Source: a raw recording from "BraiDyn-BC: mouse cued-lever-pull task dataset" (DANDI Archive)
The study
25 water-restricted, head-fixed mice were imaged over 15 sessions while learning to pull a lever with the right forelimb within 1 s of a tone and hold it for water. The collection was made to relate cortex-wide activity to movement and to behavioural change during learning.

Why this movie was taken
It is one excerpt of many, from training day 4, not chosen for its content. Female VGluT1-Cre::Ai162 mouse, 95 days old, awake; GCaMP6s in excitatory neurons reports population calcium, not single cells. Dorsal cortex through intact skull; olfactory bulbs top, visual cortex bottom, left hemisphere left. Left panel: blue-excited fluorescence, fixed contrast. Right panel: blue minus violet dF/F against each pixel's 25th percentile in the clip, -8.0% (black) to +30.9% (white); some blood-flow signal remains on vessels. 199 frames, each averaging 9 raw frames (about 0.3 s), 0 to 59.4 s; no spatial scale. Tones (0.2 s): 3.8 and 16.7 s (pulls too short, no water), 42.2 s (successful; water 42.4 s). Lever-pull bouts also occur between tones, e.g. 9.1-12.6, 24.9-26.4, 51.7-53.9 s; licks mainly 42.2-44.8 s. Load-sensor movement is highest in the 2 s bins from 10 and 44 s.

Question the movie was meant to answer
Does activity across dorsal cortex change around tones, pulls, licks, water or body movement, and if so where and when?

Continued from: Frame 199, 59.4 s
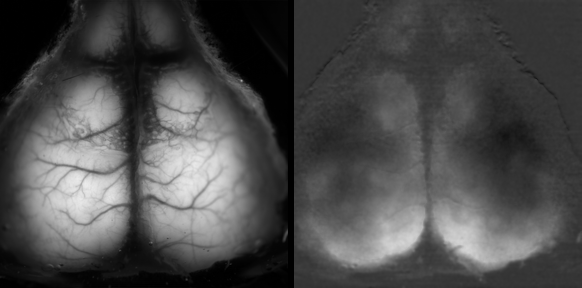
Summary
Excitatory neurons of the two hemispheres, linked by callosal, corticocortical and thalamic loops, moved together through a few recurring states. GCaMP6s pooled their calcium over many cells. From a quiet opening, a frontal-lateral-midline mode built up before the first tone (3.3 s), then gave way to limb-trunk somatosensory activity (4.8-6.6 s) as the pull and licks began, and to a cortex-wide trough. Similar sequences ran around the second tone (16.5-18.9 s) and around untoned pull bouts (9.9-13.5, 22.2-24.3, 29.4-31.5 s, the last with an early visual surge). From 32 to 39 s activation and silence alternated about every 2 s, each activation following a short pull bout or contact. The rewarded trial and a second pull bout held somatosensory cores active longest (42.6-49.2 s). Further sequences spanned the 51.7-53.9 s and, weakly, 55.0-57.5 s pulls, and the clip ended with visual-retrosplenial activation in near stillness (59.4 s). Movement and sensory feedback probably drive the somatosensory state; preparation, anticipation or arousal may drive the frontal one. Residual blood-flow signal may deepen troughs. The olfactory bulbs followed movement with a delay.

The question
Yes, most clearly around pulls and body movement. Limb somatosensory cortex rises on both sides within about 1.5 s of all 13 pull bouts longer than a single contact, by 12 dF/F points on average against 5 for time-shifted bouts, and follows the load sensor closely (r about 0.87 in 2 s bins). Response size varies: bouts at 24.9 and 55.0 s, with little body movement, give small ones. Medial frontal cortex tracks the load sensor poorly (r about 0.27) and rises before some pulls. No distinct auditory response appears, and frontal-lateral activity precedes all three tones (3.3, 16.5, 41.4 s). After two of them the pull starts within about 0.1 s, sooner than a likely reaction. Licks accompany most large sequences, so tongue and forelimb contributions overlap, and one rewarded trial cannot isolate water. The somatosensory response is nearly bilateral, with no consistent left dominance. In mice making self-initiated lever pulls, activity over much of dorsal cortex, limb somatosensory cortex above all, also predicted upcoming pulls (PMC9671502).

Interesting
1. Visual cortex often outlasts or re-emerges after frontal shutdown (14.4, 38.1, 49.5 s) and surges with retrosplenial cortex at 59.4 s, when body movement is minimal. This could reflect eye movement, visual input or an internal switch. I am confident of the pattern, unsure of its cause; pupil and eye tracking, with recordings in darkness, would test it.

2. The olfactory bulbs trail limb somatosensory cortex by about 0.3 s (r about 0.8), follow the load sensor (r about 0.83), and can stay active as cortex collapses (13.5, 31.8 s). Sniffing coupled to movement is plausible, with moderate confidence; a wholly separate drive is not shown. Simultaneous respiration recording and controlled odour delivery would test it.

3. Frontal-lateral or medial frontal activity builds up before six pull bouts, including all three tone trials (4.1, 16.8, 22.3, 29.6, 42.2, 51.7 s), but not before the short bouts of 32-38 s, and it can grow while body movement is only 0.1-0.4 of average (41.4, 28.8 s). It could mark preparation, anticipation or arousal. Confidence is low from one minute of data. Comparing pre-pull activity across many bouts with randomised tone times and with whisker and body video would separate these; brief frontal inhibition could test whether it drives the somatosensory phase.

